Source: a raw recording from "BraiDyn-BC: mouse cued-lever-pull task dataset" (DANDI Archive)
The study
25 mice were trained over 15 sessions to pull a lever with the right forelimb within 1 s of a tone and hold it for water, while activity across the dorsal cortex was imaged. The collection was made to relate cortex-wide activity to movement and to behavioural change during learning.

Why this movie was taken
It is an excerpt of training day 13, not chosen for its content. An awake, head-fixed male VGluT1-Cre::Ai162 mouse (127 days old) expresses GCaMP6s in excitatory neurons, imaged through intact skull; the signal is population calcium, not single cells. Olfactory bulbs are at top, visual cortex at bottom, left hemisphere on the left. Left panel: blue-excited fluorescence, fixed contrast. Right panel: blue minus violet dF/F against each pixel's 25th percentile in the clip, -4.3% (black) to +22.2% (white); some vessel signal remains. Each frame averages 9 raw frames (about 0.3 s), blurring fast events; 0 to 59.4 s; spatial scale not recorded. Tones (0.2 s): 3.8, 10.5, 38.8 s (pull too short); 16.8, 31.4, 44.4, 54.7 s (successful); 24.2 s (missed). Water: 17.3, 31.8, 45.0, 55.1 s. Pulls also occurred outside trials, e.g. 26.5 and 50.5 s.

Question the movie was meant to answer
Does cortical activity change around tones, pulls, licking and water, and if so where and when, and does it differ between trial outcomes?

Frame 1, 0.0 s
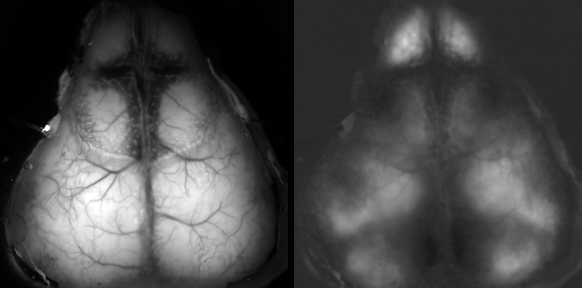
The mouse's dorsal cortex is a sheet of connected areas: frontal motor cortex plans and drives the forelimb, somatosensory cortex behind and lateral to it receives touch and limb-position signals through the thalamus, visual cortex lies at the back, and retrosplenial cortex flanks the posterior midline. The olfactory bulbs sit in front. When excitatory neurons fire, calcium enters and GCaMP6s brightens, but it decays over roughly a second, so each patch sums recent firing and neuropil activity from many cells. The experiment asks how a tone, a right-forelimb pull, licking and water engage these areas in a well-practised animal; crossed motor pathways predict a left-hemisphere contribution to the pull.

The cortex is already active, 3.8 s before the first tone. Both bulbs are strongly raised, as are matching patches in the two hemispheres over probable limb and trunk somatosensory cortex, extending back and laterally toward the whisker area, and in lateral visual cortex. Frontal motor cortex is only modestly raised, and retrosplenial cortex is low. This near-symmetry suggests shared thalamic, callosal or arousal-related drive rather than a one-limb command. No lick or pull is recorded here and body movement is low, about 0.3 of the session average, so sniffing, whisking or activity decaying from before the clip is likelier than fidgeting; residual blood-volume signal may contribute.

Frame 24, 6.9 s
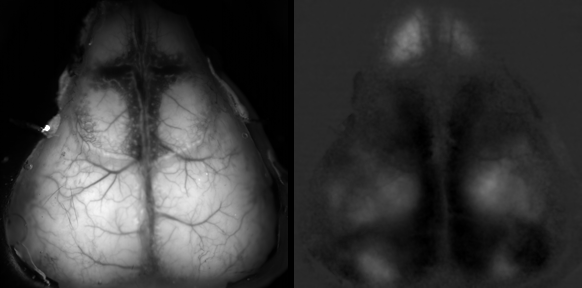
The cortex goes from low activity to a broad, bilateral activation around the first tone, in a trial where the pull was too short. Before the tone, the opening activity drains away: the right limb and trunk somatosensory patch outlasts its left partner at 1.2 s, so the two hemispheres are not locked together, and by 3.6 s bulbs and cortex are low. By 4.2 to 4.5 s both hemispheres have risen, frontal areas included, as the mouse licks (4.0 to 4.9 s) and pulls (4.3 to 5.0 s). By 5.7 s activity is concentrated in limb and trunk somatosensory cortex, with lateral visual cortex and the bulbs raised too; the bulbs climb mainly after licking stops, perhaps as sniffing resumes. Touch and limb feedback plus arousal probably drive the cortex; licking starts within 0.2 s of the tone, so tone and movement cannot be separated here.

The bright flash along the midline sinus, from 4.2 to 5.1 s, is vascular, not neuronal firing. It appears with licking and the first pull and is almost absent during the second pull at 5.6 to 6.0 s, which suggests it goes with licking or a movement made along with it.

By 6.9 s, with no water delivered, most areas have fallen. Medial frontal and retrosplenial cortex dip below baseline, reflecting reduced firing or delayed blood-volume absorption, while limb patches persist, stronger on the right.

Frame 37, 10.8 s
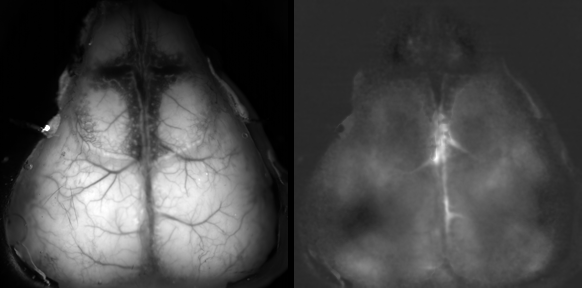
Between the two tones, activity moves through different cortical networks with no lick, pull or tone recorded. At 7.2 s, as the limb somatosensory patches collapse, visual cortex brightens briefly, more on the left, and retrosplenial cortex follows at 7.5 s. Limb, whisker and lateral visual cortex then sink deeply on both sides, lowest near 8.4 s, and the bulbs drop below baseline at 8.1 s, perhaps because sniffing slowed. Against this suppression, paired anterolateral frontal patches emerge, peak near 8.7 to 9.0 s, and fade by 9.6 s. In other mice nearby tongue-jaw motor cortex drives licking [PMC6859494], but the tongue does not touch the spout here, so this is not consummatory licking; anticipation or a spontaneous state is likelier.

By 10.2 s limb somatosensory cortex is active again on both sides, so this rise began before the 10.5 s tone, probably with spontaneous movement or posture adjustment. At 10.8 s, 0.3 s after the tone, both hemispheres are broadly raised, except a left posterolateral patch, probably whisker cortex, that has stayed low since 8.1 s. This resembles the first tone's response and fits arousal plus movement, with no clear left motor bias for the pull. The vascular midline flash recurs as licking starts at 10.8 s and the pull at 10.9 s, strengthening its link to those movements.

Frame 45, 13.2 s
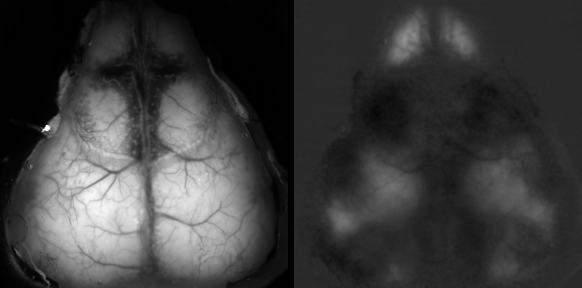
The cortex narrows from a broad tone-period activation to sustained somatosensory activity, in a second trial where the pull was too short. At 11.1 s, 0.2 s into a pull that lasts to 12.1 s, the anterior limb somatosensory area is stronger on the left. This modest bias fits touch and position feedback from the pulling right forelimb, but it is gone by 11.7 s, when both limb areas are high, so bilateral posture or body movement probably adds to it. The vascular midline flash collapses at 11.7 s and is nearly gone by 12.0 s, although the lever is still held; it follows the end of licking at 11.5 s more closely than the end of the pull.

The bulbs stay low while the mouse licks and rise strongly from 12.0 s, probably with renewed sniffing, perhaps checking for water that was not delivered. Lateral visual cortex is raised to about 12.9 s, then fades. By 12.9 to 13.2 s lateral frontal cortex falls below baseline, through reduced firing or delayed blood-volume absorption. The persisting limb and trunk activity extends posterolaterally, probably toward whisker cortex, including near the left patch that was low at 10.8 s. As after the first tone, somatosensory activity outlasts frontal activity.

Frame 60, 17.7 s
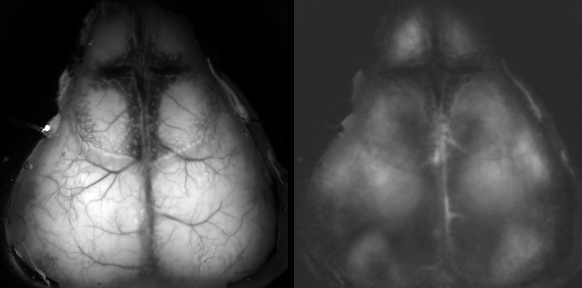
The cortex passes through an internally organised sequence between trials, then activates broadly during its first rewarded pull. By 14.7 s limb somatosensory cortex has fallen below baseline, leaving only small posterolateral patches, probably whisker cortex, while the bulbs stay active. Paired anterolateral frontal patches grow from 14.4 s to a peak near 15.3 s as the bulbs drop, and visual cortex then swings from a deep dip, strongest on the right, to a strong bilateral surge at 15.6 s. No lick, pull or task event occurs then and body movement is very low, about 0.2 of the session average, so this is probably a spontaneous state change, though eye movement could contribute. It resembles the frontal episode near 9.0 s, again with quiet bulbs.

Most areas are low by the 16.8 s tone. The mouse pulls at 17.2 to 17.8 s and licks at 17.3 to 17.5 s. At 17.7 s, 0.4 s after water, limb somatosensory, lateral frontal and visual areas are raised bilaterally, as is a right lateral patch, possibly face or mouth cortex. The bulbs are also raised, more on the left. Pulling, licking and arousal overlap here. The vascular midline flash returns from 17.1 s with the movements, and the pattern so far resembles the failed trials more than a distinct reward signal.

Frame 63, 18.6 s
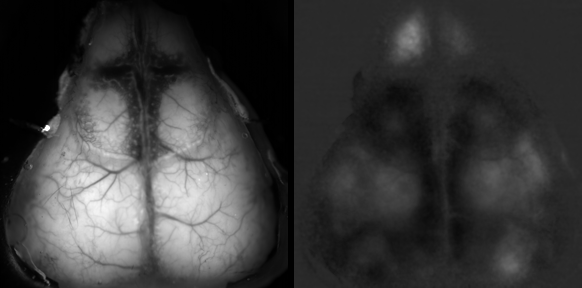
The cortex lets its pull-related activation fade within about 1.3 s of water delivery, and the areas fade in sequence. This was a short effort: the lever is released at 17.8 s and lick contacts end at 17.5 s. Frontal cortex shuts off first: it falls through 18.3 s and is below baseline by 18.6 s, apart from a faint pair of small islands, and retrosplenial cortex dips with it. Limb somatosensory cortex stays strong on both sides until about 18.3 s before dimming, and the right lateral patch, possibly face or mouth cortex, also lingers. This order repeats that of the failed trials, so it probably reflects continuing touch and posture feedback after the motor drive ends. Delayed blood-volume absorption could deepen the dips.

The frontal fall comes after licking has stopped, so it cannot show whether licking would sustain frontal activity. Visual cortex becomes lopsided, with a compact right lateral focus outlasting the left, and the left bulb stays high while the right fades. One-sided visual input or uneven nasal airflow could contribute, but neither is observed. No distinct reward signal has appeared.

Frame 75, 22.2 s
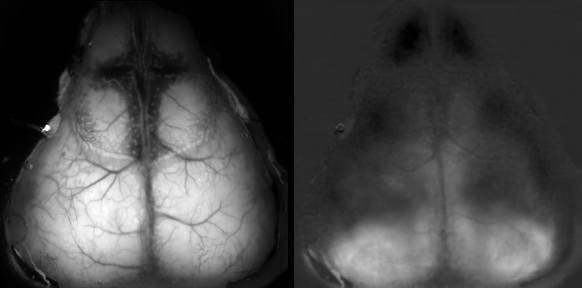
After the rewarded pull, the cortex swaps sensorimotor activity for posterior activity, with no task event, lick or pull to trigger the change and body movement at a third to a half of the session average. The suppression spreads backward: frontal and motor cortex is deepest near 19.5 s, and limb somatosensory cortex falls well below baseline by then and stays low on both sides to 20.4 s or later. It largely recovers by 21.6 s, leaving the probable whisker areas low longest, most clearly on the left. Reduced firing after movement ends could cause this, with delayed blood-volume absorption adding to it.

Visual cortex rises first on the right at 19.5 to 19.8 s, then on both sides with retrosplenial cortex. Lateral visual cortex fades by 21.3 s while retrosplenial and medial visual strips persist, and a second, much stronger bilateral visual surge follows at 22.2 s. The left bulb quiets after 20.1 s, and both bulbs then dip. Anterolateral frontal patches appear at 20.1 to 21.0 s, clearest at 20.7 s. This third frontal-visual episode with quiet bulbs supports a recurring internal state, probably quiet wakefulness, though eye movements remain possible.

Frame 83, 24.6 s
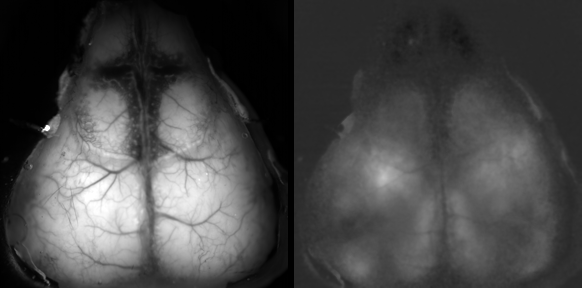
The cortex gives up its posterior-dominated state around the 24.2 s tone and shifts to limb somatosensory activity, although this trial is a miss. Before the tone, visual cortex dims at 22.5 s and surges again bilaterally at 23.4 s, while limb somatosensory areas sink slightly below baseline, more on the right, and the bulbs stay low. Small lateral patches, possibly whisker or face cortex, are active on both sides at 23.1 s; the left one lasts longer. These repeated visual surges are probably internally generated.

A compact focus appears in left limb somatosensory cortex at 24.0 s, strengthens at 24.3 s as visual cortex falls and retrosplenial strips stand out, and grows further at 24.6 s as the right side rises more diffusely, frontal cortex lifts modestly and the bulbs begin recovering. The left focus could reflect right-forelimb touch or a small movement that did not count as a pull. By 24.6 s the cortex-wide rise, about 5%, already matches the peak of the first rewarded pull, so it is not clearly weaker. It lacks the vascular midline flash, and no lick or pull is recorded, although body movement is at the session average; this separates the broad cortical rise from the flash. Tone-evoked arousal is plausible, but the left focus may have begun just before the tone.

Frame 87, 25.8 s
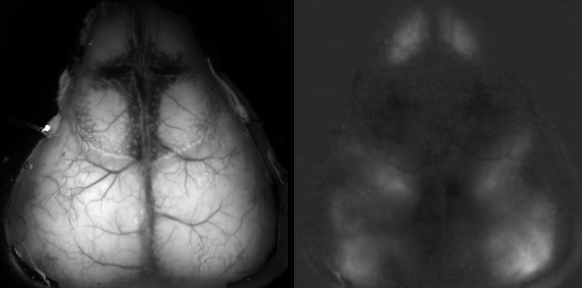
The cortex responds to the missed trial with bilateral limb somatosensory activity, so this pattern requires neither a counted pull nor licking. The left focus leads, the right catches up by 24.9 s, and both are near their peak at 24.9 to 25.2 s, which makes posture adjustment or fidgeting likelier than a right-forelimb action alone; the load sensor does record movement at about the session average. The limb peak, about 9 to 10%, is close to that of earlier pull trials. Frontal cortex peaked at 24.6 s, falls steadily from 24.9 s and is below baseline by 25.5 s, again shutting off before somatosensory cortex. The midline flash stays absent, consistent with the absence of recorded licks and pulls. The bulbs revive, left first at 24.9 s and then both, probably as sniffing resumes.

By 25.8 s the limb patches have shrunk to narrow remnants and lateral visual cortex lights up, on the right at 25.5 s and then on both sides, still stronger on the right. Retrosplenial cortex is low and the bulbs are active, so this surge does not fit the earlier quiet-bulb state; visual cortex evidently joins more than one network pattern. Eye movement or a visual input is possible but unseen.

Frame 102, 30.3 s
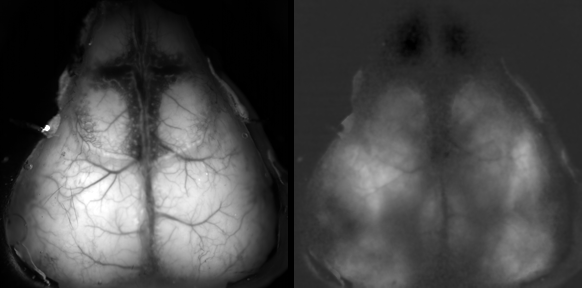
The cortex falls into its most one-sided pattern yet in the seconds after the brief 26.5 s pull, made outside a trial. Around the pull it shows little broad activation; retrosplenial strips rise and the bulbs stay high. By 27.3 s a compact left limb somatosensory focus stands out while much of the right hemisphere is below baseline, and by 28.2 s the focus has widened. Touch and position feedback from the right forelimb fits, but a weaker left focus was already present before the pull, its strengthening comes 0.8 s later, and body movement is very low by then, so the link to the pull is unproven. The right-sided dip could be reduced firing, interhemispheric inhibition or blood volume. No midline flash accompanies this pull, which came without licking.

The bulbs then fall well below baseline as paired frontal and lateral somatosensory areas rise at 28.8 s. Posterior cortex is mostly low, so frontal activity with quiet bulbs need not include a visual surge. Retrosplenial strips are bright at 28.2 s and again at 29.4 s. By 30.3 s somatosensory, frontal and visual areas are broadly active, 1.1 s before the next tone and without a recorded lick or pull. Spontaneous movement, arousal or anticipation could drive this, and it will complicate reading any response to that tone.

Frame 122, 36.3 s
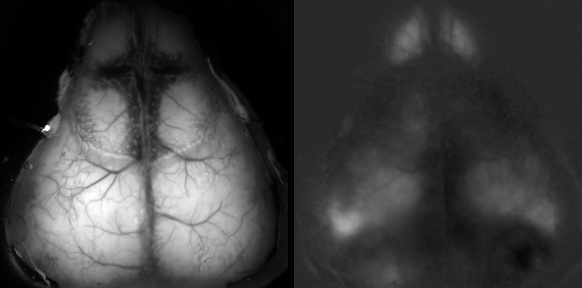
The cortex sustains its second rewarded response far longer than its first, and the movement is longer too: the mouse pulls from 31.7 to 33.3 s, briefly again at 33.9 s, and licks from 31.7 to 33.7 s, against well under a second in the first rewarded trial. So the quick fade after the 16.8 s trial is not a fixed consequence of water, and duration probably follows the movement. Just before the tone, the earlier broad activity has receded to left limb somatosensory cortex, a small right lateral patch and a right visual focus. By 32.4 s, 0.6 s after water, both limb areas and lateral frontal cortex are strongly raised, while medial frontal and retrosplenial cortex lag. The right limb area is brighter than the left, so more than the pulling right forelimb is involved. The vascular midline flash returns at 31.8 s, repeats until 33.6 s and is gone at 33.9 s, closely spanning the licking.

Lateral frontal activity persists to about 34.2 s, just beyond the last lick, which fits licking or motor drive, but again falls before somatosensory cortex. The bulbs stay low through most of the licking and climb strongly from 33.3 s, as posterolateral, probably whisker, cortex emerges and becomes a left-biased focus by 35.4 s. Rodents often couple sniffing with whisking [PMC4887653], which would fit. By 36.3 s frontal and right lateral visual cortex dip below baseline, leaving weakening limb, whisker and bulb activity.

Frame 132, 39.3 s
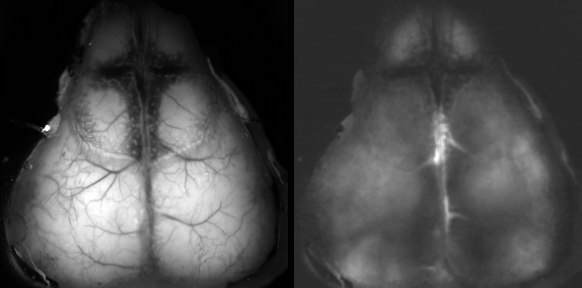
The cortex winds down from the rewarded trial, passes through another weak frontal-then-visual sequence, and is broadly recruited at the 38.8 s tone, in a trial where the pull was too short. Limb somatosensory cortex collapses by 36.9 s, while the probable whisker foci last longer, especially on the left. Faint paired frontal patches appear at 37.2 s as the bulbs go quiet, joined by a brief, mainly right visual surge at 37.5 s, but they persist at 37.8 s with both bulbs active again. Bilateral visual activity follows at 38.4 s, when only the right bulb remains raised. This loosens the link between this sequence and quiet bulbs.

A weak right limb somatosensory focus emerges at 38.4 to 38.7 s, just before the tone, so a left-limb or postural movement may have begun early. By 39.3 s, 0.5 s after the tone, with the mouse licking (39.1 to 39.5 s) and pulling (39.2 to 39.8 s), both limb areas, lateral visual cortex, the bulbs and a right lateral strip, possibly face cortex, are raised; retrosplenial cortex lags. The vascular midline flash returns at 39.0 s with these movements. Neither limb area leads at 39.3 s, which again favours whole-body movement plus arousal over a left-hemisphere forelimb signal.

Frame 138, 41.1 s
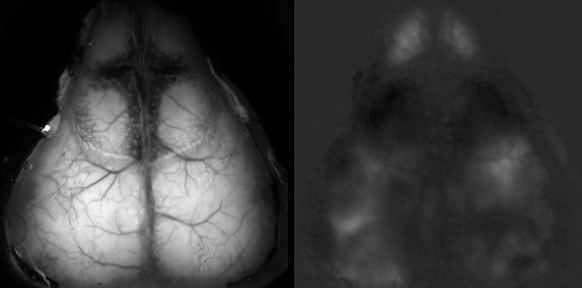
The cortex moves from broad activation to sensory activity that outlasts frontal drive, without water. Limb somatosensory and lateral visual cortex strengthen on both sides through 39.6 to 40.2 s, and the probable whisker areas join. Licking ends at 39.5 s and the pull at 39.8 s, and the vascular midline flash has gone by 39.9 s while these areas stay bright, so the cortical signal is not simply the same movement effect; it outlasts the recorded movement, partly because GCaMP6s decays slowly.

Frontal cortex fades from 39.9 s and is well below baseline by 41.1 s, again through reduced firing or delayed blood-volume absorption. Visual cortex dims from 40.5 s, first on the right. The left limb area fades before the right, where an anterolateral limb patch persists, so this late activity does not favour the hemisphere opposite the pulling limb.

The bulbs rise as licking ends and are strongest around 39.9 to 40.8 s, and a narrow left whisker focus remains at 41.1 s. The same bulb-whisker pairing followed the second reward, so it does not require water; sniffing and whisking in search of it would fit, though neither is visible.

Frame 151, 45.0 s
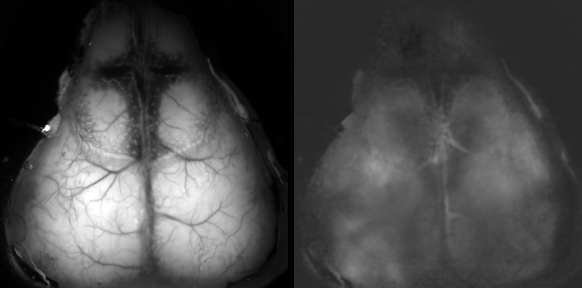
The cortex cycles through several network states between trials, then is broadly recruited as it earns a third reward. By 41.7 s frontal cortex is deeply suppressed. Retrosplenial strips rise as the bulbs go quiet at 42.3 s, and limb somatosensory cortex, the left whisker focus and the bulbs reactivate together, peaking near 42.9 s. A strong bilateral visual surge follows at 43.8 s with the bulbs still active, further weakening the quiet-bulb association. No task event, lick or pull triggers these shifts; spontaneous movement or internal state probably does.

A compact left patch, probably hindlimb or trunk cortex, dips repeatedly, lowest at 41.7 to 42.0 s and again at 44.1 to 44.4 s. Its local reduction could be inhibition or blood-volume absorption.

Licking starts at 44.6 s, before the pull at 44.9 s, and at 44.7 s the vascular midline flash is at its strongest as both hemispheres begin to rise. By 45.0 s, 0.6 s after the tone, that dip has gone and both hemispheres are raised, frontal cortex included, with a left forelimb focus that fits right-forelimb feedback, while the flash has already fallen sharply although the pull continues without licking. The bulbs are low, unlike in the earlier rewarded trials after water, perhaps from a breathing pause. Water is only just arriving, so this is mainly tone-, lick- and pull-related activity.

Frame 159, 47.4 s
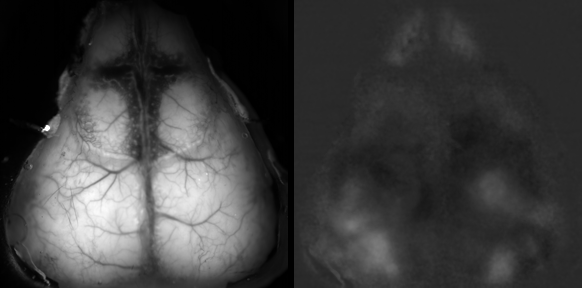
The cortex turns its broad pull response into sensory-weighted activity after water, then lets most of it go within about 2.4 s, faster than after the second reward and after a shorter pull (44.9 to 45.9 s). The vascular midline flash is weak by 45.3 s and gone by 46.2 s while both hemispheres remain raised. The left limb lead is brief: by 45.6 s the right limb somatosensory area is stronger, and it remains a compact focus at 47.1 s. Left-limb contact or posture adjustment could explain this; no lick contact is recorded after this water drop, so drinking is not the obvious cause.

The bulbs climb from 45.3 s and peak near 46.2 to 46.5 s, just after the left probable whisker focus at 45.6 to 46.2 s, a third bulb-whisker pairing after a pull trial that fits sniffing with whisking. Lateral frontal cortex again fades first. A left lateral patch, perhaps whisker or face cortex, drops below its active neighbours from 45.9 to 46.5 s, through local inhibition or blood-volume absorption.

By 47.4 s limb and bulb signals are weak, while left visual cortex brightens beside a fading right visual focus, as the posterior areas begin to dominate again.

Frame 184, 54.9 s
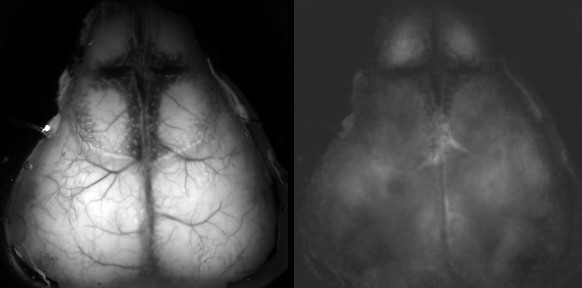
The cortex repeats its internally organised sequence, makes a pull outside a trial with only weak recruitment, then activates widely at the last tone. Paired frontal patches emerge at 48.6 s; the bulbs rise briefly at 49.2 s, then fall below baseline as strong bilateral visual activity joins the patches at 49.8 s. The frontal rise, which peaks near 50.1 s, could be preparation for the 50.5 s pull, but similar episodes occurred without a recorded pull.

Around the pull, at 50.4 to 50.7 s, frontal, limb and lateral face areas are weakly raised on both sides, with no licking and no midline flash. By 51.0 s frontal and most visual activity has collapsed, while the bulbs are strongly raised and probable limb and whisker cortex faintly so on both sides. Unlike after the 26.5 s pull, the left hemisphere does not dominate, so one-sidedness is not a fixed feature of untimed pulls. Limb cortex is deeply low by 52.5 s, through reduced firing or blood-volume absorption. Frontal patches return with the bulbs active, and visual foci strengthen by 53.7 s as the bulbs quiet.

At 54.9 s, about 0.2 s after the tone and as the pull begins, both hemispheres and the bulbs are raised and the vascular midline flash returns at less than half its usual strength; no lick contact is recorded yet. This early activity fits arousal and movement better than a reward response.

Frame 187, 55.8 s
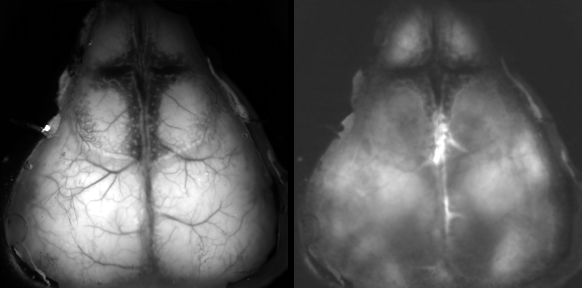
The cortex builds its fourth rewarded response mainly in somatosensory areas, on both sides. Limb somatosensory cortex climbs at 55.2 and 55.5 s, after a brief pull (55.0 to 55.2 s), while the vascular midline flash is weak, so this rise is not just that movement effect. Neither hemisphere clearly leads, again favouring posture and whole-body feedback over a right-forelimb signal alone. A small low patch in left hindlimb or trunk cortex at 54.9 s fills in by 55.2 s, as a similar one did during the 44.4 s trial.

At 55.8 s, 0.7 s after water, the mouse starts licking and begins a second, long pull, and the flash returns far stronger. A pull alone at 55.0 s gave only a weak flash, so licking, or the stronger movement that comes with it, is the likelier source. Lateral cortex brightens at the same time, most on the right in probable face or mouth cortex. Drinking fits, since tongue contacts are recorded, but a similar strip appeared without water at 39.3 s, also during licking. The bulbs and right visual cortex stay raised, while medial frontal and retrosplenial cortex lag.

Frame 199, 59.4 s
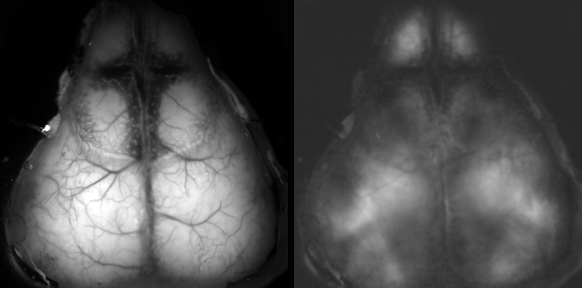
The cortex holds its fourth rewarded response for more than 4 s after water, much like the second and unlike the first and third. The behaviour differs in the same way: here the mouse licks until 57.3 s and pulls until 58.5 s, so the length of the response probably follows the length of the movement. Left limb somatosensory cortex leads at 56.1 to 56.4 s and the right matches it by 57.0 s, which fits right-forelimb feedback joined by whole-body movement. The vascular midline flash stays strong on and off to 57.3 s, the last lick, falls by 57.9 s, recurs at 58.2 s during the pull and is weak by 58.8 s, so licking is not its only trigger.

At 58.2 s left activity shifts medially, probably toward hindlimb or trunk cortex. The bulbs sag at 56.4 s while the mouse licks, then climb as licking ends to a peak near 58.2 to 58.8 s, as probable whisker bands sharpen on both sides, again fitting sniffing with whisking. Lateral frontal cortex fades first, as licking and then the pull end, and by 59.4 s limb cortex is dimming too.

Across the clip, pull trials share broad bilateral recruitment and sensory-outlasting-frontal decay; the miss is shorter than most but as strong as the first rewarded trial, response duration rises with the time spent pulling and licking, and no distinct reward pattern appears.

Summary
The dorsal cortex works as connected areas whose excitatory neurons are driven by sensation, movement and internal state; GCaMP6s sums that population activity over about a second. This cortex was rarely still. Tones in pull trials (3.8, 10.5, 16.8, 31.4, 38.8, 44.4, 54.7 s) were accompanied by broad, bilateral recruitment, as at 17.7 and 45.0 s, together with licking and pulling. Frontal cortex then faded first, while limb somatosensory and probable whisker cortex stayed active, often with the olfactory bulbs, as at 59.4 s. This probably reflects continuing touch and posture feedback, plus sniffing and whisking, after motor drive ends. Rewarded responses lasted from about 1.3 s (first) to over 4 s (second and fourth) after water, in step with how long the mouse pulled and licked. Between trials, frontal patches and visual surges recurred without task events or licks (near 9.0, 15.6, 22.2 and 43.8 s), as they also do when this mouse rests without the task, and broad activation at 30.3 s preceded a tone. Dips below baseline could be reduced firing or blood-volume absorption.

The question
The movie answers it partly. Activity clearly changes around tones with pulls: 4.5, 10.8, 17.7, 32.4, 39.3, 45.0 and 54.9 to 55.8 s show bilateral recruitment, strongest in somatosensory cortex. The one miss, with average body movement but no pull or lick, gave a mainly limb somatosensory response (24.6 to 25.2 s) about as strong as the first rewarded trial. The second to fourth rewarded trials were larger (about 9 to 12% across cortex, against 6 to 6.5% in short-pull trials), but the first was not, and size and duration went with longer pulling and licking; no distinct water pattern appears. The same mouse at rest shows similar broad recruitment with unrewarded, tone-free pulls, so movement probably explains most of it; in a visual choice task, too, widespread bilateral activity appeared when mice moved and not when they held still [PMC8324299]. A left-hemisphere bias fitting the right forelimb is brief or inconsistent (11.1, 45.0, 56.1 s). Licking often began within 0.3 s of the tone, so tone, pull, licking and arousal need many aligned trials to separate, especially since activity sometimes began before the tone.

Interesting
1. The bulbs rose just after licking stopped in all seven lick bouts (about 1 to 7% during, 6 to 12% in the next 1.5 s), with probable whisker cortex alongside (35.4, 45.9, 58.2 s). Sniffing and whisking are locked together in rodents and can express reward expectation [PMC4887653], so sniffing may resume once the tongue stops. Fairly sure of the timing here, unsure of the cause; in another mouse the bulbs already climbed during licking. Record breathing and whiskers, then block nasal airflow.

2. Bulbs and cortex can separate: at 30.3 s the bulbs are well below baseline while somatosensory, frontal and visual areas are active. Slowed breathing or a changed internal state could do this. Fairly sure of the separation; test with respiration, pupil and blood-volume measurements.

3. The midline vascular flash closely followed lick bouts, was absent in the miss, at 30.3 s and in brief pulls without licks (26.5, 50.5 s), and was strongest at 55.8 to 57.3 s. Yet this mouse also shows it at rest with pulls and body movement but no lick contact, so strong movement suffices. The sinus brightens even in the uncorrected fluorescence, which favours less blood in it, or a slight displacement, over engorgement. Fairly sure it is not neuronal; test with body video and calcium-insensitive fluorescence.

